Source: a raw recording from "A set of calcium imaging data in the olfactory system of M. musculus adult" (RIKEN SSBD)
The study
A collection of two-photon GCaMP recordings from olfactory sensory neurons and mitral/tufted cells in living adult mice, with nasal airflow controlled. Trials vary airflow rate, odor, dilution, and periodic versus continuous airflow.

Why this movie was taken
It is one trial of the butyric acid series (1:100, read from the label 'Bu100') in a tracheotomized mouse. GCaMP3 reports calcium in the olfactory bulb, in mitral/tufted cell dendrites in glomeruli (inferred). Artificial sniffing runs at one cycle per 0.6 s (inferred). Odor exposure lasts 12 s; its time was not recorded, and onset near 55 s (so end near 67 s) is inferred from other trials. Both panels show the same 449 x 24 µm strip. Top: fluorescence in gray. Bottom: dF/F against the mean of 48-53 s, blurred by 4 µm; black no change, red +30%, yellow +80%, white +150% or more, blue -25%, cyan -50%. Frames are 0.102 s apart, each the mean of 3 scans, covering 48.0-75.8 s of an 81 s recording. Motion and bleaching are not corrected, and the fixed scale can clip.

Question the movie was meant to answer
Does calcium in this strip change around the odor exposure or with the sniff cycle, and if so where, when and in which direction?

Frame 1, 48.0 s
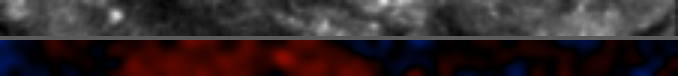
The strip is a thin slice through the olfactory bulb's input layer, where olfactory sensory axons carrying the same receptor type converge on a glomerulus and release glutamate onto mitral and tufted cell dendrites. GCaMP3, probably in those dendrites, brightens as calcium enters during synaptic drive and spiking, with local inhibitory interneurons shaping the response. Because the mouse breathes through a tracheal tube, pumped airflow alone ventilates the nose. In other work airflow itself can drive sensory neurons, so sniff-locked calcium may occur without odor; butyric acid should then recruit glomeruli whose receptors bind it and perhaps suppress others.

The system is now in clean air, several seconds before the inferred odor onset, and already unevenly active. Mottled neuropil fills most of the strip, with a compact bright spot about 8 µm across that could be a small cell body or a dendrite cut end-on. Calcium signal sits modestly above its own 48–53 s mean, by roughly 10–20%, across about 170 µm of mostly dim neuropil, enough for two or more glomeruli, while the rest stays near baseline. This may be one phase of a sniff-coupled rhythm or a spontaneous burst; a single frame cannot separate these from slight tissue movement.

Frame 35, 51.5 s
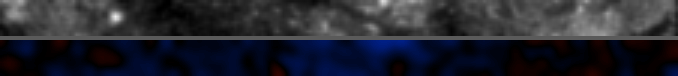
Mid-strip dendrites beat with the artificial sniff although no odor is present. Their calcium swings between about 15% above and 15% below its mean, with crests at 48.7, 49.3, 49.9, 50.5 and 51.1 s and lows between them, so the dips near 50.9 and 51.5 s are troughs of this rhythm. Crests 0.6 s apart fit airflow-driven sensory input, as olfactory sensory neurons respond partly to the mechanical force of moving air [PMC7378796]. The compact bright spot moves only about 0.1 µm at this period, too little to produce such swings, so they most likely report calcium in one glomerulus tuned to airflow.

The neighbouring neuropil behaves differently. The brighter neuropil begins about 10–18% above its mean and subsides to 5–10% below it by 49.6 s, a slow relaxation from an earlier event. It and the dim neuropil then show only weak rises at the same period, the clearest in the dim neuropil at 50.4 s, while the far neuropil stays flat. Airflow therefore drives these glomeruli unequally.

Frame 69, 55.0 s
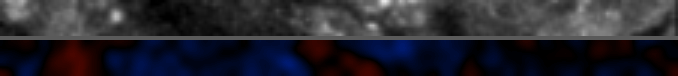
Mid-strip dendrites keep responding to each clean-air sniff, and one neighbouring patch begins to join them. Mid-strip calcium crests at about 15–20% above its mean at 51.7, 52.3 and 52.9 s, weakens to barely above the mean at 53.5 s, then recovers to about 10% at 54.1 and 54.7 s, with troughs 10–20% low. Its dip at 53.8 s and rise at 54.3 s therefore belong to an airflow-paced cycle of varying strength rather than to a lasting low state.

The patch beside the compact bright spot, on the side away from the dim neuropil, rises about 5% at 52.3 s, is near baseline at 53.2 s, and reaches about 13% at 54.1–54.2 s and again at 54.7 s. The bright spot hardly joins in, so this is probably shared synaptic drive to dendrites within one glomerulus. Its crests also come about one sniff apart, and they precede the inferred odor onset, so airflow-driven input is the safer reading, though that onset is uncertain. No strip-wide odor response is evident yet.

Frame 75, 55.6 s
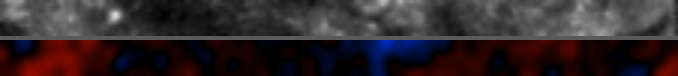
The glomerular patch beside the compact bright spot now holds its calcium up, and at the very end it starts a faster rise. Its centre stays about 10–13% above its mean through most of this sniff cycle, then at 55.6 s a separate focus at its outer edge jumps from near baseline to about 17%, widening the active area. The dim and brighter neuropil are still near or below baseline at that moment, so this patch is the first to turn up, as expected if its sensory axons respond earliest. This fits the start of a butyric acid response at the inferred onset, although the activity at 54.1–54.7 s leaves growing airflow drive possible.

The airflow-paced mid-strip dendrites are in a trough at 55.1 s, make a weak crest near 55.3–55.4 s and fall to about 13% low by 55.6 s. The bright spot has moved less than a micrometre, so this remains better explained by the sniff rhythm than by displacement. Whether the weak crest means that odor is already reducing the drive cannot be told from one cycle.

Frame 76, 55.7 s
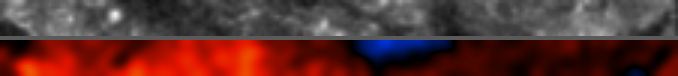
The glomerular neuropil now fires together on a large scale: within a single 0.1 s step, calcium rises across about 165 µm, from the previously active patch, past the compact bright spot and through the dim neuropil beyond it. The patch climbs from nearly 20% to about 30–35% above its mean, while the dim neuropil jumps from near baseline to roughly 25–45%. No spread is visible at this frame rate, so a shared volley from sensory axons, driving dendrites of probably two or more glomeruli, fits better than activity creeping outward from the patch.

This rise clearly exceeds the 10–20% clean-air elevation over a similar extent at 48.0 s, strengthening the case for butyric acid arriving with a sniff. Low baseline fluorescence in the dim neuropil inflates dF/F, and movement may contribute, but the bright spot holds its place. The far neuropil rises only weakly, and the mid-strip structures stay about 20% low, so recruitment is regional. Whether it outlasts this sniff remains open.

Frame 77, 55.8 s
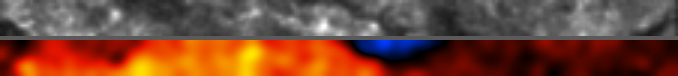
The calcium response grows and recruits another stretch of glomerular neuropil. The brighter neuropil between the dim region and the mid-strip structures jumps from about 10% to 40–55% above its mean in one 0.1 s step, while the dim neuropil climbs to roughly 45–75%. Dendrites are now active across about 245 µm. The original patch gains less, staying mostly near 30–40%.

The new stretch lags the dim neuropil by up to a frame and rises nearly uniformly, so its glomerulus probably has a longer latency, as expected if sensory inputs differ in odor sensitivity; spread through local circuits is less likely but not excluded. Its bright processes also brighten in raw fluorescence, so low baseline cannot explain this rise, and the scale favors calcium entry, probably driven by butyric acid. The mid-strip structures stay about 20% low and the far neuropil is only weakly raised, so recruitment remains regional.

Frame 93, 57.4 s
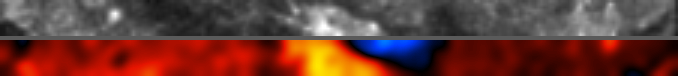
The response peaks, then becomes selective, with a fresh volley at each sniff. The excited neuropil crests first near 56.0 s, with the dim neuropil at about 75% and the brighter neuropil near 95%. Both slip back by 56.2–56.3 s, then surge again at about 56.6 s: the dim neuropil returns to about 70–90%, the brighter neuropil reaches about 150%, where the scale clips, and the far neuropil joins at about 20–35%. A third crest follows in the brighter neuropil near 57.1 s, at about 120%, while the dim neuropil manages only a shoulder near 35%. By 57.4 s they stand near 20–25% and 70–80%. Glomeruli probably differ in odor sensitivity, and fast adaptation of the weaker sensory input, or inhibition, could curb the dim one although odor should still be present.

The mid-strip dendrites do the opposite: they fall to 20–30% below their mean and also lose their clean-air beat, staying flat through cycles that should each have brought a crest. Tissue displacement alone would leave the beat visible, so butyric acid is probably suppressing this airflow-driven glomerulus, through inhibition or loss of its sensory drive. A small tissue shift has begun, under 1 µm so far, and could add to the low level.

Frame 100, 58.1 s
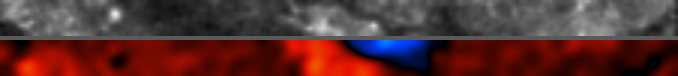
The active glomeruli receive another, weaker sniff-paced volley, and the patch begins the next. The original patch leads, rising at 57.5–57.6 s to roughly 30%, with a small focus near 50%. The brighter neuropil regains about 80% at 57.7–57.8 s, while the dim neuropil reaches only about 25–30%. This crest comes two sniff cycles after the 56.6 s surge, with the 57.1 s crest between them, so input appears to be paced by the sniff.

By 58.0 s the brighter neuropil has dropped to about 35–40% and the dim neuropil to about 15%. This is a trough between volleys rather than the end of the response, because the patch and its focus are already climbing again at 58.1 s. Successive crests in the brighter neuropil are shrinking, and in other work such fading during prolonged odor reflects mainly reduced sensory input [PMC4585128]. Halving within about 0.25 s is fast for GCaMP3, so the size of each pulse should be read with care. The mid-strip dendrites remain about 25% low and still show no beat of their own.

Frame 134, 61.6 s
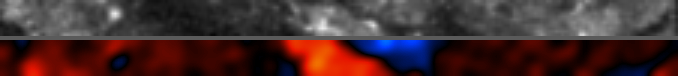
Two glomeruli keep firing with every sniff while the dim neuropil adapts. The brighter neuropil's core crests six more times, at 58.3, 58.9, 59.5, 60.2, 60.8 and 61.4 s, reaching about 75–90% above its mean each time and falling to about 35–45% between crests. The original patch swings between about 12–15% and 26–28%, with its focus near 45–50% at crests, and turns up slightly under 0.1 s before its neighbour. Calcium that only partly clears within 0.6 s leaves a raised floor under the pulses, so much of the steady elevation is probably summed sensory drive.

The dim neuropil pulses only weakly, and its crests shrink from about 20% to 12%; the far neuropil slides from about 10% to 5%. In similar preparations, habituation to prolonged odor has been traced to reduced sensory input rather than failing glutamate release [PMC4585128].

The mid-strip dendrites stay 20–30% low with almost no beat. The tissue does shift, by about 1–2 µm in all by 60 s, but a shift cannot erase a rhythm, so the deficit is probably real odor-evoked suppression with displacement adding to it.

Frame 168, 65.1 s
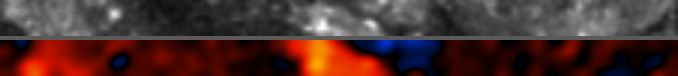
The two odor-driven glomeruli go on answering every sniff, without a pause or a recovery. The brighter neuropil's core crests every 0.6 s, from 61.9 to 65.0 s, at about 65–70% above its mean and drops to about 30–35% between crests, a little below the 75–90% of the preceding seconds. The original patch swings between about 12–15% and 23–28% and shows no fading. Some adaptation in one glomerulus and little in the other fits sensory inputs of different sensitivity. The dim neuropil holds only small pulses, about 2–9% above baseline, and the far neuropil stays near 5%.

The mid-strip dendrites remain low but begin to beat again. Their swing grows from about 6% to about 12–15% by 64.5–65.1 s, between roughly 25% and 12% below the mean, and their crests come about 0.1 s after those of the brighter neuropil. The tissue has been nearly still since 60 s, so this is more likely partial escape of airflow or odor input from suppression than movement, although signal spreading from the bright neighbour could contribute.

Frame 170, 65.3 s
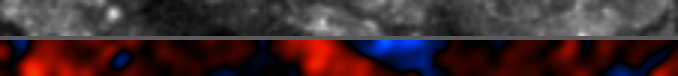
Both odor-driven glomeruli drop out of their latest volley, the patch slightly ahead. The brighter neuropil's core slides from just past its crest, near 60% above its mean, to about 37% at 65.2 s and 27% at 65.3 s. The original patch falls from about 22% to 14% at 65.2 s and has already begun to turn up at 65.3 s, while its neighbour is only reaching its low. The inferred odor end is still more than a second away, so this is one trough between sniff-paced volleys, as calcium clears between inputs.

The mid-strip deficit deepens at the same time, to about 20–25%, as its small beat passes through a trough shortly after the others begin to fall. Both neighbours losing signal together argues against sideways displacement and fits a shared sniff rhythm.

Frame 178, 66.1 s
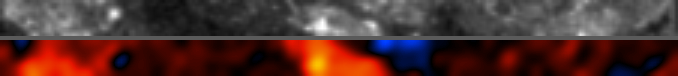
The two glomeruli continue to pulse at the sniff period, each with its own timing. The brighter neuropil's core climbs from about 25–30% above its mean at 65.3 s to 50–55% at 65.6 s, sinks to about 28% at 65.9 s, then rises steeply to about 63% at 66.1 s. The original patch leads twice: it crests near 27% at 65.5 s, falls to about 12% by 65.8 s, and is back near 24% at 66.0 s while its neighbour has only begun to rise.

Troughs about 0.6 s apart fit sensory volleys paced by artificial sniffing, and a lead of about 0.1 s extends the latency difference seen at onset, probably from differing odor sensitivity. Adaptation has not silenced these inputs. The dim neuropil barely joins, remaining within about 10% of baseline.

The mid-strip dendrites repeat a smaller beat, from about 25% to 15% low, cresting about 0.1 s after the brighter neuropil. Three neighbours cresting in sequence cannot be explained by a single tissue movement.

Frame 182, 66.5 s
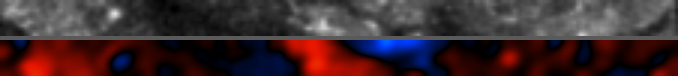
The two sniff-paced glomeruli let this volley's calcium decay while odor should still be arriving, and the original patch again seems ready to lead the next. The brighter neuropil's core holds near 60–65% above its mean at 66.2 s, then falls steadily to about 30% by 66.5 s, as calcium clears between inputs. The original patch drops from about 27% to 16%, but its focus turns up to about 30% at 66.5 s, while its neighbour is still falling. The patch's low at 66.4 s comes about 0.6 s after its previous one, adding another cycle at the sniff period.

The dim neuropil slips about 5% below its mean beside the brighter neuropil. The mid-strip dendrites crest about 0.1 s after their neighbour, at 66.3 s, then fall back to about 25% low, another small beat on top of a continuing suppression. In the steady far neuropil, one spot about 10 µm across climbs to roughly 25%, perhaps a single cell or dendrite, or structure moving into focus.

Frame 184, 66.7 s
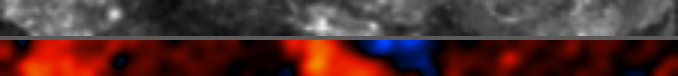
The two responding glomeruli receive another sniff-paced volley, and the original patch leads again, as its early upturn hinted. Its focus climbs from about 30% at 66.5 s to about 40% above its mean by 66.7 s. A second focus about 25 µm away joins at 66.6 s, and the active area fills out to roughly 55 µm, suggesting that more dendrites of the same glomerulus are being driven. The brighter neuropil's core turns up about one frame later, to about 36% and then 50%, with most of its gain in the last step. The patch shows no fading late in the inferred exposure, whereas the brighter neuropil's crests have slowly shrunk from about 75–90% near 59 s, a modest adaptation.

The dim neuropil only returns to about 5% above its mean, so the drive remains selective. The mid-strip dendrites begin another small upturn from about 25% low. The far spot stays near 25% while the glomeruli pulse, which fits slow calcium or a structure moved into focus better than sniff-paced input.

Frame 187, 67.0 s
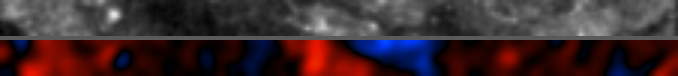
The two responding glomeruli let go of the latest volley's calcium, and the original patch again moves first. Its focus slides from about 40% above its mean at 66.7 s to 27% at 67.0 s, and the patch as a whole halves from about 29% to 14%. The brighter neuropil's core eases only to about 44% at 66.8 s, then falls to about 36% and 28%. The lead on the falling side suggests earlier sensory drive to the patch. The brighter neuropil peaked lower than one sniff earlier, about 50% against 63%, in line with its slow adaptation.

The mid-strip dendrites crest near 15% low at 66.8 s, after the glomeruli, then sink to about 22% low, while the dim neuropil returns to its mean. The inferred odor end is now, so the decay alone cannot signal odor offset; the next volley, due within about 0.1–0.3 s, is more telling.

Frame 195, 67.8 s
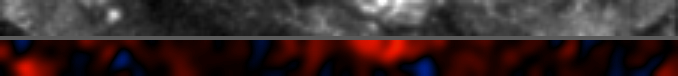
The strip changes state here, probably as butyric acid leaves: the brighter neuropil loses its sniff-paced calcium while the neighbouring mid-strip dendrites emerge from their long suppression. One more volley arrives about 0.6 s after the last, with the original patch again turning up first. The brighter neuropil jumps from about 27% above its mean to 45% at 67.3–67.4 s, then falls to about 5% by 67.8 s, well below earlier troughs of about 30%.

The mid-strip dendrites go from about 17% below their mean at 67.5 s to near baseline at 67.7 s and about 25% above it at 67.8 s, brightening clearly in raw fluorescence. The tissue does not move back during these 0.3 s: the compact spot and neighbouring processes hold their places. A real release from odor-evoked suppression, with rebound, therefore fits best. In other work, suppressed mitral/tufted calcium usually accompanies reduced glutamate input rather than lateral inhibition [PMC8059884], so returning airflow drive may be part of this release. The patch's focus persists near 25%, so the next volley must test whether the odor response has ended.

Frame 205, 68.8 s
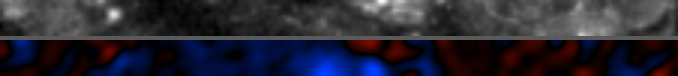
The odor response has ended, and the mid-strip dendrites take over the rhythm. The brighter neuropil misses the volleys due near 68.0 and 68.6 s, and its calcium signal sinks below its mean, reaching about 25% low at its core by 68.8 s. The original patch fades to baseline, its focus making only shrinking bumps, from about 26% at 67.8 s through 15% at 68.3 s to near baseline. This fits butyric acid clearing soon after the inferred end, with an undershoot perhaps from lingering inhibition or depressed sensory input.

The mid-strip dendrites crest at about 30% above their mean at 67.9 s, slip to about 7% at 68.2 s, climb to 35% at 68.5 s and fall to about 4% by 68.8 s. Two crests one sniff apart, above the clean-air range of about 15–20%, fit returning airflow drive boosted by rebound from suppression. Displacement is a poor explanation, since the tissue position has hardly changed since 60 s and the brighter neuropil does not mirror these crests.

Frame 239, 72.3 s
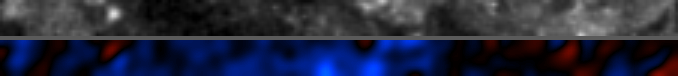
The strip returns to clean-air pacing: the mid-strip dendrites keep beating once per sniff while their rebound drains away. Their crests fall from about 17% above the mean at 69.0–69.1 s through 14% and 8% to near the mean by 71.0 s, and stay within about 5% of it at 71.5 and 72.1 s, with troughs about 15% low between them. The two processes thus separate: rebound from odor-evoked suppression lasts about 2–3 s, whereas airflow drive continues at a swing of roughly 15–20%, as before the odor.

The brighter neuropil holds its deficit, about 20–30% at two fixed cores, and its own weak clean-air pulse, about 4–5% before odor, has almost vanished. The dim neuropil drifts about 6% low and also nearly loses its pulse. Lingering inhibition or depressed sensory input could cause both effects. A high–low pair flanking the compact spot reflects the lasting 1–2 µm tissue shift. A sideways shift of that size accounts for only a few percent at the two cores, but an axial focus change could deepen the undershoot. Near-baseline far neuropil argues against uniform bleaching.

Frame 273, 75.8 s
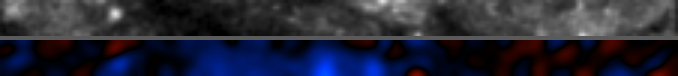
The glomerular layer stays in its post-odor state, with airflow pacing confined almost to the mid-strip dendrites. These still crest every sniff, at about 72.6, 73.3, 73.9, 74.5, 75.1 and 75.7 s, reaching near or just above their mean and falling to 12–19% below it between crests. Their swing matches the clean-air beat before odor, so this glomerulus has recovered its airflow response around a slightly lower level.

The brighter neuropil's two cores remain about 25% below their mean and show almost no pulse, hardly changing for 3.5 s. Depressed sensory input or inhibition could persist this long, and the missing pulse supports reduced drive, but such a fixed level also allows a lasting focus change. The high–low pair beside the compact spot, and a small structure at the strip's edge that stays raised from about 73.4 s, reflect slight displacement. The dim neuropil stays about 6% low, while the far neuropil is near baseline. The best evidence for an odor response remains the earlier staggered volleys and the simultaneous silencing of the mid-strip beat, not these slow offsets.

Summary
In the olfactory bulb's input layer, sensory axons sharing a receptor type drive mitral/tufted dendrites within a glomerulus, while interneurons limit that drive. GCaMP3, probably in those dendrites, reports the resulting calcium. In clean air (48–55 s) the mid-strip dendrites already beat every 0.6 s, by roughly 10–20% either side of their mean, while their neighbours pulsed by only a few percent. At 55.6–55.8 s calcium rose within 0.2 s across about 245 µm, probably several glomeruli, and crested again at about 56.6 and 57.1 s. The dim and far neuropil then faded within about 2 s to a weak response, whereas the original patch and the brighter neuropil fired with every sniff until about 67.4 s, the patch leading by just under 0.1 s. The mid-strip dendrites did the reverse: during odor they sat 20–30% low and nearly lost their beat, which partly returned from about 64 s. At 67.6–67.9 s, as the odor response ended, they rebounded to 30–35% above their mean, drained back over 2–3 s, and kept beating with the airflow. The brighter neuropil stayed about 20–25% low to the end. A tissue shift of about 1–2 µm developed between 55 and 60 s and persisted; it adds to the slow offsets but cannot create or erase the rhythms.

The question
Yes, on both counts. Around the inferred exposure, calcium increases in several regions from 55.6–55.8 s and stays raised in two of them to about 67.5 s, while it decreases in the mid-strip dendrites from about 55.6 to 67.6 s. A 0.6 s rhythm, matching the inferred sniff cycle, runs through the whole movie: mainly in the mid-strip before and after odor, and mainly in the brighter neuropil and the original patch during it. No airflow trace confirms locking, odor timing is inferred, and one trial without an air-only control cannot prove that butyric acid caused the switch. The late undershoot of the brighter neuropil (68.8–75.8 s) is the least certain change, because a focus shift could deepen it.

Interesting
1. The original patch turned up 0.07–0.09 s before the brighter neuropil, on average, across the sniffs from 58 to 67.4 s. Different receptor sensitivity could set this order. Fairly sure of the lead, although it is shorter than one frame; unsure of its cause. Unaveraged scans and a dilution series should show latency shortening at higher concentration.

2. The dim neuropil responded strongly at 55.8–56.6 s but barely pulsed by 65–67 s, while its neighbours continued. Weaker sensory input may adapt, and habituation to prolonged odor has been traced to reduced sensory input [PMC4585128]; presynaptic shutdown is the alternative. Sure about the selectivity, unsure of the mechanism. Imaging sensory terminals, with GABA-B receptors blocked, would separate these.

3. Butyric acid appears to silence an airflow-driven glomerulus: the mid-strip beat shrank from a 10–12% amplitude to about 2% and rebounded at offset without any tissue movement. Fairly sure of the suppression, unsure of its origin. Lateral inhibition followed by rebound is one possibility, but suppressed mitral/tufted calcium usually accompanies reduced glutamate input [PMC8059884], so loss of sensory drive is as likely. Glutamate imaging on the same dendrites, with a calcium-insensitive red marker and local GABA-A blockade, would test it.

